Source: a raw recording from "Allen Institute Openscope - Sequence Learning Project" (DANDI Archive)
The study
Head-fixed mice on a running wheel passively watched three 2 s greyscale natural movie clips (A, B, C) while a multi-plane two-photon microscope imaged four visual cortical areas at two depths each. Random-order sessions came before and after training sessions, in which A-B-C was repeated for 50 min, then 20 min of random order.

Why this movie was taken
It is one of many recordings, not chosen for its content, and may be uneventful. Awake male mouse 695164, 142 days old, Cux2-CreERT2;Camk2a-tTA;Ai93(GCaMP6f); posteromedial visual cortex (PM), 249 µm deep; about 6 min into a training session, repeats 60-70 of 500, with one earlier training session on record. GCaMP6f in upper-layer excitatory neurons brightens when a cell fires. Left: fluorescence. Right: same field as dF/F against each pixel's median in this clip, black 0% to white +52%, so steady brightness is removed. Flickering speckle is noise. Clip 0-59.32 s, 142 frames, about 0.42 s apart (4 raw frames averaged); 1.2 µm pixels. Clips run back to back without grey: A at -1.2 s, B 0.8, C 2.8, A 4.8, and so on. Recorded running speed is 0 throughout. Motion-corrected by the authors, cropped, shrunk and smoothed; brief events are blurred. Orientation may be rotated or mirrored.

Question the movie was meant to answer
Which cells in this PM plane change fluorescence during the repeated sequence, when, and is there any consistent relation to the clips?

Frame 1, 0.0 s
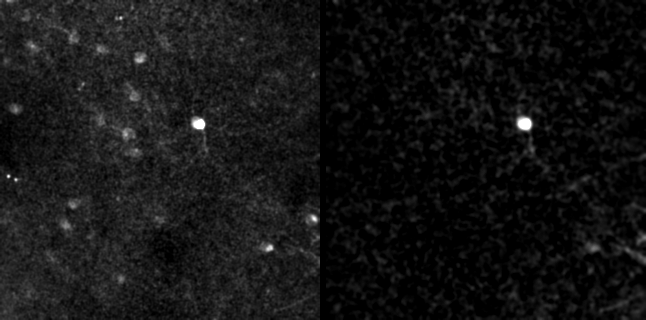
This plane holds layer 2/3 excitatory neurons of PM, a higher visual area that receives input from primary visual cortex and, in other studies, responds to patterned and moving scenes. When one of these cells fires, calcium enters through voltage-gated channels and binds GCaMP6f. Fluorescence rises within tens to hundreds of milliseconds and decays over roughly a second, so each brightening reports a recent spike or burst. Firing here is typically sparse. The experiment asks whether the A-B-C loop, already repeated some 60 times this session, recruits particular cells at particular moments. Because the mouse is stationary, running cannot explain changes, though arousal or eye movements could.

About 1.2 s into clip A, one neuron near the middle of the plane dominates: its soma saturates the dF/F scale, and a thin process leaving it, probably a dendrite, is also raised, as expected if spikes carry calcium into the arbor. Fine neurites and a soma toward one edge are weakly elevated. Most other somata, some ring-shaped because GCaMP is largely excluded from the nucleus, sit near their medians, so they show no detectable extra firing. The active cell may be responding to A, carrying over calcium from C, or firing spontaneously; one frame cannot separate these.

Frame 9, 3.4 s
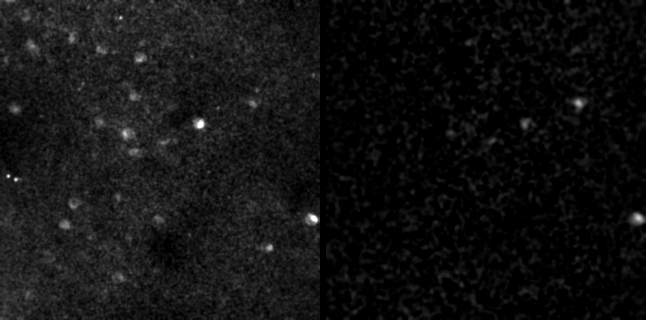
The central neuron fires a second burst during B, then falls largely silent as other cells become active. Its soma dims by 0.4 s, so calcium was being cleared late in A, but it saturates again by 1.3 s and peaks around 1.7 s, about 0.9 s into B. Calcium then also fills a branching dendrite running away from the soma, confirming the process seen earlier. Back-propagating spikes opening dendritic calcium channels probably explain this. By 2.1 s the dendrite has nearly faded while the soma stays bright, probably because thin branches clear calcium faster.

A second soma, about 105 µm from the central one, starts rising at 0.4 s, late in A, peaks moderately at 0.8 s and is back at its median by 1.3 s, so its short burst belongs to the end of A. By 2.9 s the central soma is only weakly raised and a neuron at the edge of the plane has brightened. C began about 0.1 s earlier, which is less than one frame, so that cell may have started firing late in B or just after C began. By 3.4 s, 0.6 s into C, another neuron is active. This handover could follow the movie content, but one pass cannot exclude spontaneous firing.

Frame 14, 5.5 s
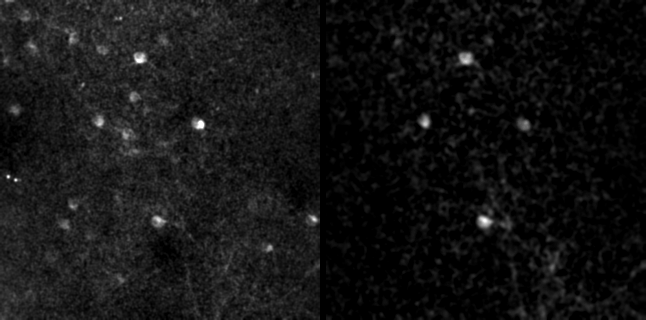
The plane goes from near silence late in clip C to a cluster of firing around the return of A. The two cells active at 3.4 s fade by 3.8 s as a different neuron brightens for about one frame. At 4.2 s, 1.4 s into C, no cell stands clearly above its median, so firing here is intermittent even under continuous stimulation.

At 4.6 s, still in C, one neuron near the edge brightens and another starts to rise. The second saturates at 5.0 s, 0.2 s into A, so its firing began before A and cannot be purely an onset response. The central neuron also fires again by 5.0 s, faintly raising its dendrite, then dims by 5.5 s as calcium clears. By then two more somata have brightened, one with a short process, along with fine neurites whose parent cells are uncertain. The other of these two somata is the one that fired late in the previous A, so it has now been active in both As.

Shared visual drive or an arousal change could explain the clustering. The central cell was saturated 1.2 s into the previous A; here it is already fading at 0.7 s, so phase-locking is not supported for it. The soma active in both As is a better candidate, though two passes are few.

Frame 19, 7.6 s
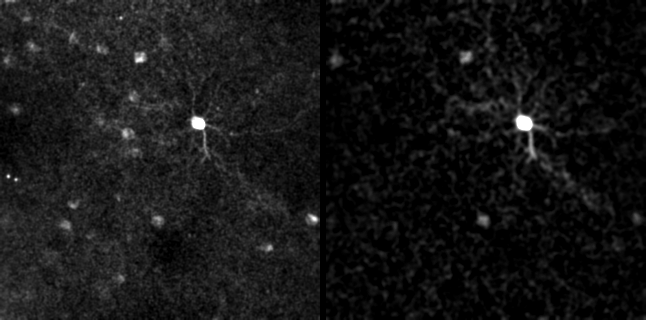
The central neuron fires its strongest burst in this interval during B, at nearly the same point as in the previous repeat. It is near its median by 6.7 s, then its soma and thickest dendrite start rising at 7.2 s, 0.4 s into B. By 7.6 s the soma saturates and calcium fills dendrites on several sides, probably through back-propagating spikes. The earlier large burst peaked 0.9 s into B, so two passes now support a B-related response. The strong signal late in the first A did not recur at this strength, and two matches could still be coincidence.

During A, the fine neurites of uncertain origin turn out to converge at the plane's edge, so they probably belong to one neuron just outside it. They light up together at 5.9 s, fade by 6.3 s, and rise again more weakly at 6.7 s, suggesting two bursts with fast clearance in thin branches. Another soma is active only at 5.9-6.3 s.

The soma that also fired in the first A stays raised throughout this one, with peaks at 5.5 and 6.7 s, and brightens again at 7.6 s in B. The soma with the short process, active at 5.5 s, also returns weakly at 7.6 s. Some cells therefore fire in both clips, so A and B do not engage separate groups on this pass.

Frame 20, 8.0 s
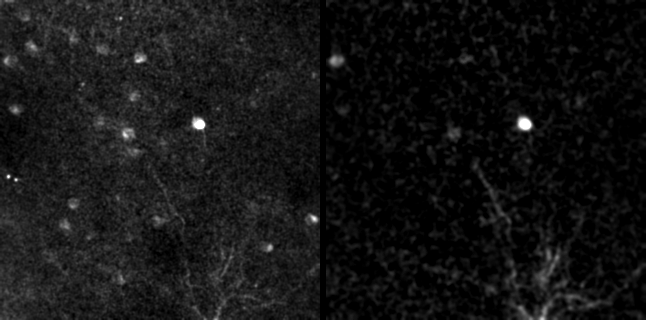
The neuron just outside the plane fires during B, as the central neuron's burst begins to clear. Between 7.6 and 8.0 s, 1.2 s into B, several branches converging at the plane's edge brighten together, including a long, thin one reaching toward the middle of the plane. Calcium appearing across the arbor within one frame fits back-propagating spikes better than local synaptic input to one branch. If this is the same cell that was active in A, as its position and branch pattern suggest, it is not A-specific.

The central soma stays saturated while its dendrites return almost to baseline. The same pattern appeared 1.3 s into the previous B, supporting faster clearance in thin branches and a repeatable burst time, though still from only two passes. Two somata raised at 7.6 s fade, while one at another edge brightens, so the active group continues to turn over within the clip.

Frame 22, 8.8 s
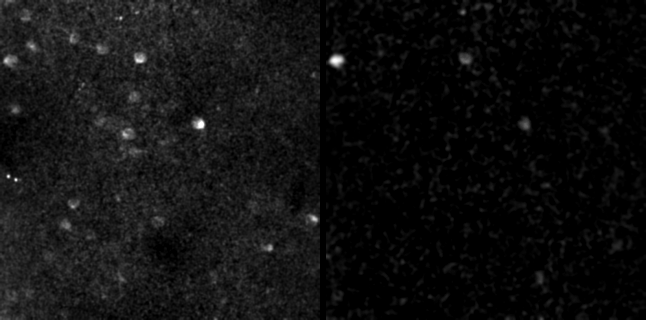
The plane's B-period burst dies away as a different neuron takes over at the switch to C. The cell just outside the plane loses nearly all its dendritic signal by 8.4 s, fitting one short burst followed by rapid calcium clearance in thin branches. The central soma drops below saturation over the same step and is only weakly raised by 8.8 s, so its firing has largely stopped. This late-B decline resembles the previous pass.

The edge neuron active at 8.0 s dims at 8.4 s, then brightens strongly at 8.8 s, suggesting two bursts. The second rise falls within one frame of C's onset, so it may have begun late in B or just after the switch; the first burst was clearly in B. The cell that brightened at this transition in the previous repeat lies on the opposite side of the plane and is quiet now, so the switch did not recruit the same neuron twice. The present edge cell was instead briefly active late in the previous C, at 4.6 s. Another soma near the centre peaks only at 8.4 s; two others are faintly raised at 8.8 s, one of them the central cell.

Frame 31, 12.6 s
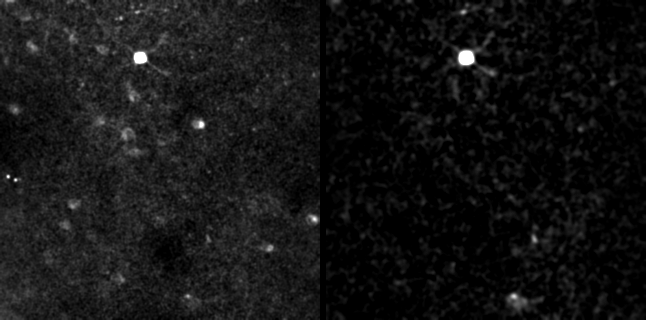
The plane falls nearly silent during C, then one neuron fires increasingly through A. The edge cell that was bright at C's onset fades through 9.3 s and is near its median by 10.1 s, so its late-B burst did not continue. At 10.1 s, 1.3 s into C, no soma is clearly active, much like the lull 1.4 s into the previous C. Weak drive from that part of the clip could explain both, but two passes are few.

The neuron that now takes over is the one that fired late in the first A and at 5.5 and 6.7 s in the second, so it has been active in three As running. It is already clearly raised at 10.9 s, within a frame of A's onset, so its firing began at or just before the switch. It then climbs to saturation by 11.8 s and fills several dendrites by 12.6 s, suggesting repeated spikes outpaced calcium clearance. A response to A is now a reasonable guess, although the bursts differ in onset and strength and this cell was also raised in B at 7.6 s.

The central neuron stays near its median, so A did not recruit it detectably. Two small structures also brighten at 12.6 s, but altered outlines of other cells suggest a focus shift may contribute.

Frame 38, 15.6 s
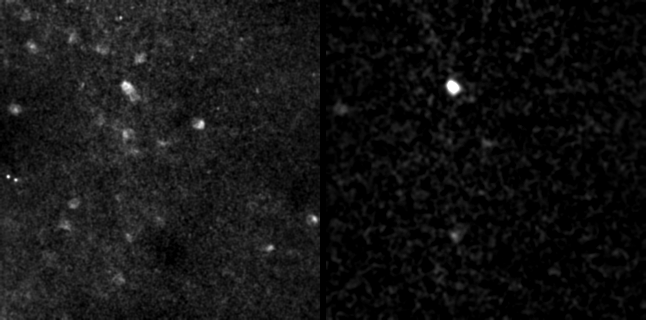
The A-active neuron falls silent as B begins, and a neighbouring cell takes over late in B. The first soma loses its dendritic calcium by 13.0 s, is still moderately raised at 13.5 s and is at its median by 13.9 s, so its long burst ended around the A-B switch. It rises weakly again at 14.7-15.1 s. The neighbour starts rising clearly by 14.3 s, 1.5 s into B, saturates at 14.7 s and stays saturated 0.8 s into C. Its firing therefore preceded C, and the sustained signal probably reflects further spikes plus slow somatic clearance.

The central neuron does not repeat its B burst: it stays at its median throughout this B, when earlier passes showed it rising or still raised. This weakens the B-locking idea, although responses can fail from trial to trial.

One of the small structures from 12.6 s persists at 13.0 s, favouring real firing over a brief focus shift; the other vanishes.

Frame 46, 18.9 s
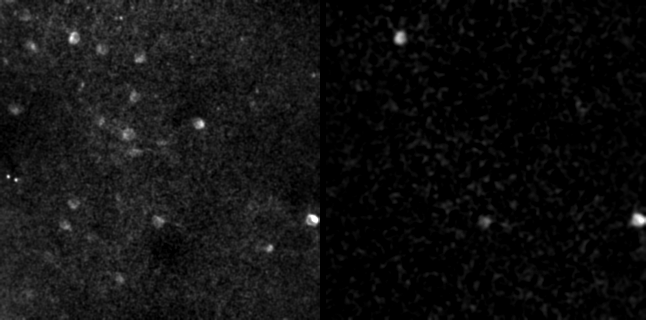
The plane stays active through mid-C, hands over to a new neuron around the C-A switch, then falls almost silent late in A. The cell that took over late in B is still saturated at 16.0 s, 1.2 s into C, when an edge soma also peaks; both have faded by 17.7 s. The earlier lulls at this point in C therefore did not recur, which weakens my suggestion that this part of the clip drives the plane weakly.

Another soma, at most barely raised at 16.4 s, is saturated with several dendrites filled at 16.8 s, just as A starts. Its firing probably began at the very end of C, although one frame is too coarse to fix this. The dendrites lose most of their calcium by 17.2 s, yet one is raised again at 17.7 s, suggesting a second burst. The soma is only faintly raised by 18.5 s, then rises again at 18.9 s. This is the cell that also fired at 5.9-6.3 s, in the second A.

The neuron that was active in the first three As stays at its median through this one, so its A-related firing is not obligatory. A different edge neuron brightens sharply by 18.9 s, only 0.1 s into B, so its firing probably began late in A.

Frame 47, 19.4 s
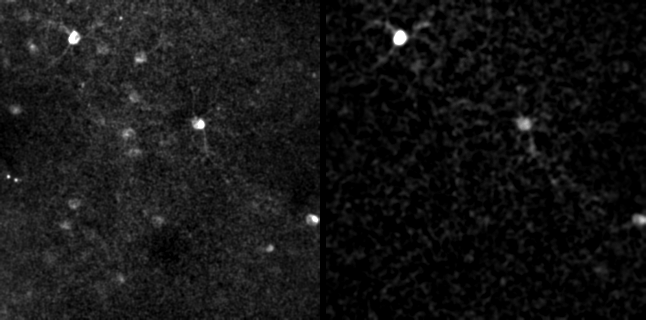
The plane shifts into B-period firing, and the neuron near the middle starts to respond again. Its soma was near median at 18.9 s but is clearly raised at 19.4 s, 0.6 s into B, with calcium in the dendrite below it and a fainter hint above. If this is the same central cell as before, as its position and dendrite suggest, it has now risen during B in three of four passes. That partly restores the B-related idea: the miss in the third pass may be trial-to-trial failure, though this cell also fired in A.

A second neuron, already raised at 18.9 s, now saturates, and calcium fills dendrites on several sides of its soma. Back-propagating spikes from a continuing burst probably explain this. Its rise was under way 0.1 s into B, so B's content probably did not start it, though it could have prolonged it. The edge neuron is already dimming, which fits a short burst around the A-B switch, and another weakly raised soma returns to near median.

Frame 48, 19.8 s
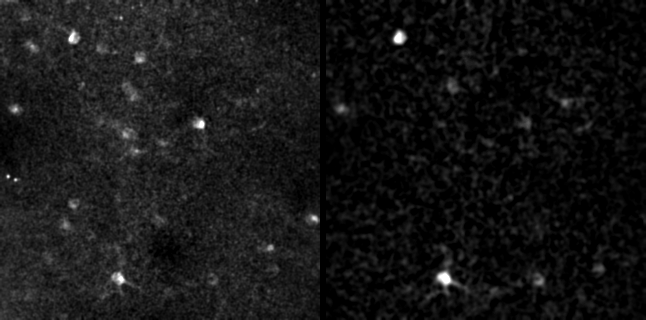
A new neuron fires a strong burst 0.6-1.0 s into B as the previously active cells go quiet. Its soma rises from near median to saturation within one frame, and calcium also fills dendrites on several sides, as expected from back-propagating spikes. Unlike the cells that rose around the A-B switch, this one started well within B, so B's content could have driven it, though one pass cannot show that.

The central soma is already only faintly raised and its dendrite has lost its signal, whereas at similar times in the first two B passes it was at or near its strongest. Its B response this time is therefore weak and short, which tempers the support I gave B-locking at 19.4 s. The second neuron keeps a saturated soma but its dendrites clear, so its burst is probably ending; the edge neuron returns to near median.

Several other somata, one ring-shaped, rise faintly together; weak shared drive or a small focus shift could explain this.

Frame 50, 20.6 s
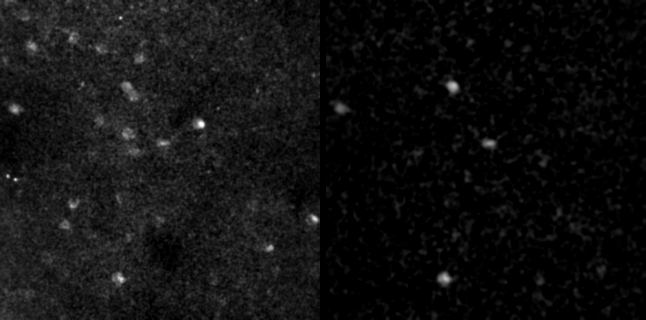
The B burst winds down and a few other neurons take over before C begins. The neuron that burst at 19.8 s loses its dendritic calcium by 20.2 s, and its soma drops below saturation and dims steadily to 20.6 s. That fits one short burst in mid-B, followed by faster clearance in thin branches than in the soma. The second neuron is weak by 20.2 s and near median by 20.6 s, so its burst has also ended.

One of the somata that was only faintly raised at 19.8 s brightens by 20.2 s and holds at 20.6 s. That favours real firing over the focus shift I suggested, at least for this cell; the ring-shaped one fades. It is the same neuron that took over late in the previous B, at 14.3-14.7 s, and it again rises 1.4-1.8 s into the clip, more weakly. It was quiet late in the first two Bs, so this is a two-pass coincidence worth following rather than an established response. Another soma brightens only at 20.2 s, and a small elongated structure near the central neuron appears at 20.6 s, perhaps a neurite or the edge of a soma.

The central neuron returns to near median, confirming a weak B response.

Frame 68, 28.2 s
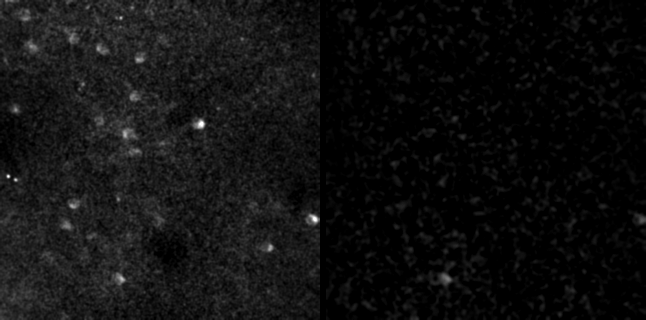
The plane moves from scattered firing into a deep quiet spell, so the clips alone do not reliably drive these cells. The neuron active late in B dims to a low by 21.4 s, then fires again in C, peaking at 22.3 s, so it is not confined to B. Two other somata are modestly active around 21.9 s, one of them a close neighbour of a cell that has just dimmed. At 22.7 s, 1.9 s into C, a small soma about 160 µm from the central neuron gives a brief, moderate burst; it was faintly raised in the previous C as well.

During A an edge neuron is raised from 23.6 s and peaks at 24.4 s, and another cell is briefly active at 23.6 s. The neuron that fired in the first three As is silent for most of this one and brightens only weakly at 24.8 s, as A ends.

From 25.2 s the plane is almost silent. The central neuron shows no B burst at any time between 25.2 and 26.5 s, further weakening B-locking, and no soma is clearly recruited late in B. By 28.2 s only the mid-B neuron of the previous cycle is weakly raised, now in C, with the edge cell fainter still. Lower arousal or a change in gaze could explain the lull; neither is visible.

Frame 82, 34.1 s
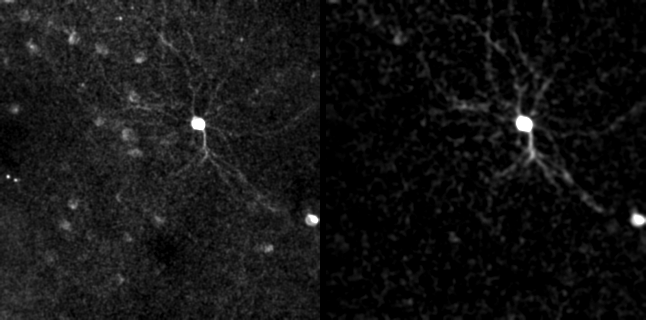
The lull lasts through A and B, then breaks in C with the central neuron's most extensive burst so far. From 29.0 to 31.1 s no soma stands clearly above its median, including the neuron that fired in the first three As. At 32.0 s, 1.2 s into B, the central cell is at most barely raised, at a point where it was saturated in the first two repeats. It is weakly raised at 33.2 s, 0.4 s into C, more so at 33.7 s, then saturated at 34.1 s, with calcium filling dendrites on all sides, including the thick branching one below. Back-propagating spikes from a strong, recent burst probably explain this.

Most of that rise came well after B ended, so calcium left over from B cannot account for it. B-locking now looks unlikely; slow changes in excitability or arousal remain possible.

An edge neuron, faint during B, fires two bursts over the same second: it is strongly active at 33.2 s, drops to less than half by 33.7 s, and is near saturation at 34.1 s. The two cells therefore overlap in their large bursts, but the edge neuron started first and dipped while the central cell was still rising, which argues against one common trigger for the whole event. A separate thin neurite is raised only at 33.2 s; its parent cell is unclear.

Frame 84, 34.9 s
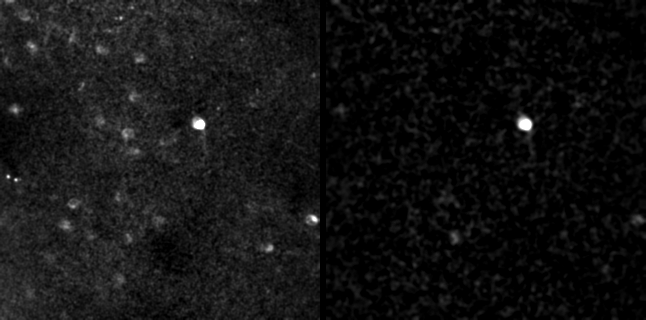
The central neuron's burst ends late in C, and its dendrites lose calcium well before its soma. Between 34.1 and 34.9 s the signal at the dendritic fork falls by about four fifths, while the soma's rim, which is not clipped by the display, falls by only about a quarter to a half. Most fine branches are near baseline by 34.5 s, and by 34.9 s only a trace of the thick lower dendrite remains. Thin branches probably clear calcium faster because they have more membrane, and so more pumps, per volume. A few further spikes are possible, but the fading arbor argues against another large burst.

The edge neuron drops well below saturation by 34.5 s and is faint by 34.9 s, so its burst ended at about the same time. Both declines began before A started at 34.8 s, so the clip switch did not cause them.

A small soma about 160 µm from the central cell, with a faint process, brightens modestly at 34.5 s, 1.7 s into C, then dims. It is the same cell that fired briefly 1.9 s into C at 22.7 s and was faintly raised in the C before that. A weak response to C is possible, but it did not stand out in every C.

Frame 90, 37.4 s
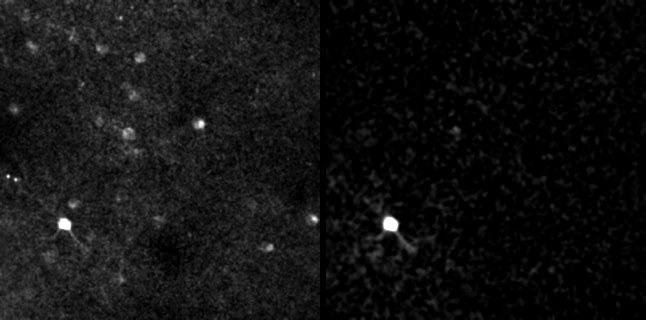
The plane's activity passes during A from the central neuron to a neuron elsewhere, which fires at least two bursts across the A-B switch. The new cell is near its median at 36.2 s, but by 36.6 s its soma is bright and several dendrites are raised. That is 0.2 s before B, so B's onset did not start it; late-A content, anticipation of B or spontaneous firing could have. By 37.0 s most dendritic calcium has cleared while the soma stays saturated. At 37.4 s, 0.6 s into B, the branches refill more strongly, so back-propagating spikes from renewed firing are likelier than slow decay.

The central soma dims, recovers slightly at 35.8 s with a trace of dendritic signal, then nears median by 36.6 s, consistent with a few extra spikes. An edge neuron, faint at 34.9 s, bursts again, peaking at 35.8 s. Three other somata brighten briefly: one with a faint process at 35.3 s, another only at 35.8 s and a third at 37.0 s.

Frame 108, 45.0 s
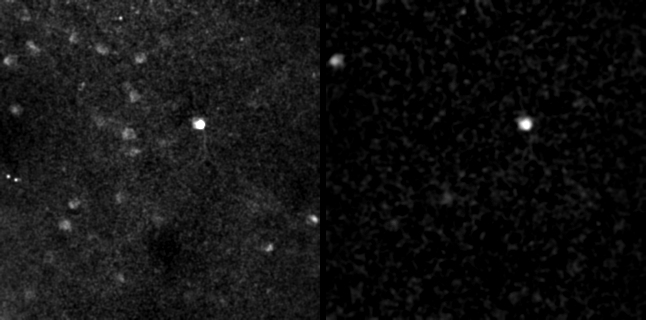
The plane returns to brief, scattered firing, with different cells active at successive moments, until the central neuron fires repeatedly from the A-B switch into early C. The neuron that burst across A-B is almost back to its median by 38.7 s, so its second burst had ended within B. A ring-shaped soma, only faintly raised at 37.4 s, jumps to near saturation by 38.3 s, 1.5 s into B, holds at 38.7 s and has cleared by 39.5 s. Early in C, at 39.1 s, the neuron that fired in the first three As brightens for one frame, so it is not strictly confined to A; one other soma is moderately active at 40.0 s and another weakly at 40.4 s.

That A-related neuron then fires again in A, weakly from 41.7 s and more clearly by 42.5 s, after failing in the two previous As. Nothing stands out at 41.2 or 43.8 s.

The central neuron brightens moderately at 42.9 s, just as B begins, is at its median by 43.8 s, and fires again from 44.2 s, 1.4 s into B, with its soma near saturation by 45.0 s and faint calcium in its lower forked dendrite. It therefore does fire in this B, but at its start and end rather than 0.9 s in, where it peaked in the first pass, so no fixed B phase emerges. An edge soma rises with it from 44.6 s; shared drive or coincidence could explain the overlap.

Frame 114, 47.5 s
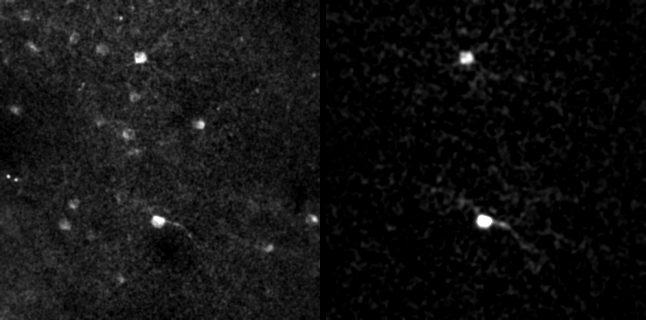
The plane hands firing from the central neuron to one pair of cells in C, then to another pair early in A. The central soma falls from near saturation to faint by 45.4 s, ending the run of activity it had kept up since late B, and the overlapping edge soma fades with it.

By 45.9 s, 1.1 s into C, two neighbouring neurons are bright, one with calcium in a process. That cell dims within a frame, then fires again, more weakly, by 47.1 s; the other stays saturated through 46.3 s and clears over the next two frames. C therefore does not consistently bring a mid-clip lull.

Between 47.1 and 47.5 s, two different cells rise from near median to strong signal. One saturates and fills a long dendrite; the other has fainter branches, probably reflecting back-propagating spikes in both. This 0.3-0.7 s window after A's onset allows a visual response. They are the same two neurons that brightened together 0.7 s into A at 5.5 s. The one with the fainter branches has also fired in three other As (at 0.4-0.8, 10.9-12.6 and 41.7-42.5 s), and the other was weakly active 0.5 s into A at 35.3 s. An A-related response is now plausible, above all for the first, although both have stayed silent in several As.

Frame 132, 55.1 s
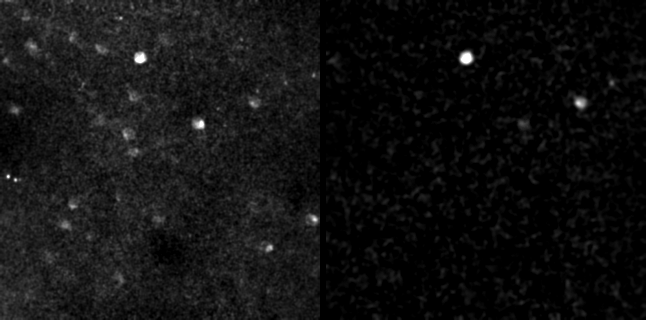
The A-active neuron fires to the end of A, goes quiet, and then bursts again through the next A, making it the strongest candidate for an A-related response. By 48.8 s, at the A-B switch, its soma saturates and calcium fills dendrites on several sides, probably through back-propagating spikes. Its companion has faded to a trace, so that burst was shorter.

The A-active soma is faint 1.2 s into B and at its median by 50.5 s, but fires again at 50.9 s, right at the B-C switch, and decays by 52.2 s. It starts rising by 53.0 s, within a frame of A's onset, saturates by 53.9 s with little dendritic signal, and is still near saturation 0.3 s into B. Counting the earlier bursts, it has now fired clearly in six of ten As and weakly at the end of a seventh, and been silent in three. The burst at the B-C switch shows that the preference is not exclusive. The companion does not return.

Another neuron with a process fires late in A and again at 49.6 s, in B, clearing by 50.5 s. A different soma, barely raised at 54.7 s, is bright by 55.1 s; with B so young, its firing probably began late in A.

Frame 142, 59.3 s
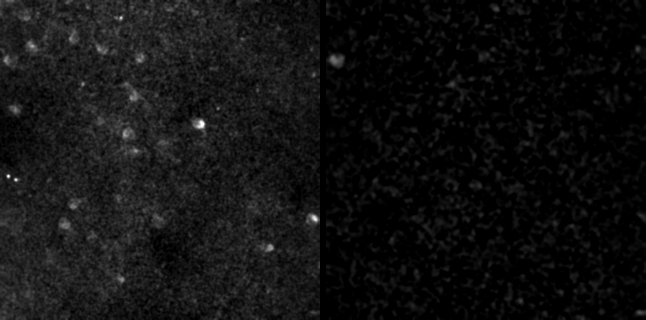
The plane becomes sparse through the rest of B and C. The A-active neuron is still moderately raised at 55.5 s but near its median by 56.0 s, as is its companion, so their firing stopped early in B. The central neuron rises only weakly at 55.5 s, 0.7 s into B. Late in B, at 56.8 s, one neuron gives a brief, moderate burst; it is the cell that fired late in B at 14.3-14.7 and 20.2-20.6 s, but it missed most other Bs.

One neuron near the edge fires modestly at 58.1 s, 1.3 s into C, and is nearly back to median by 58.5 s, suggesting only a few spikes. A neighbour closer to the edge is weakly raised at 58.9-59.3 s, so its firing began around the C-A switch. The A-active neuron is still quiet at 0.5 s into A; because the clip ends here, a later response cannot be excluded.

Across these ten passes, brief bursts move among many cells, and most show no consistent relation to the clips. The exception is the A-active neuron, which fired clearly in six of ten As, weakly at the end of another, and much less in C. The small soma that fired at 15.6, 22.7 and 34.5 s did so only in C, but in few passes. Unreliable visual responses on top of spontaneous or state-dependent firing would fit this mixture.

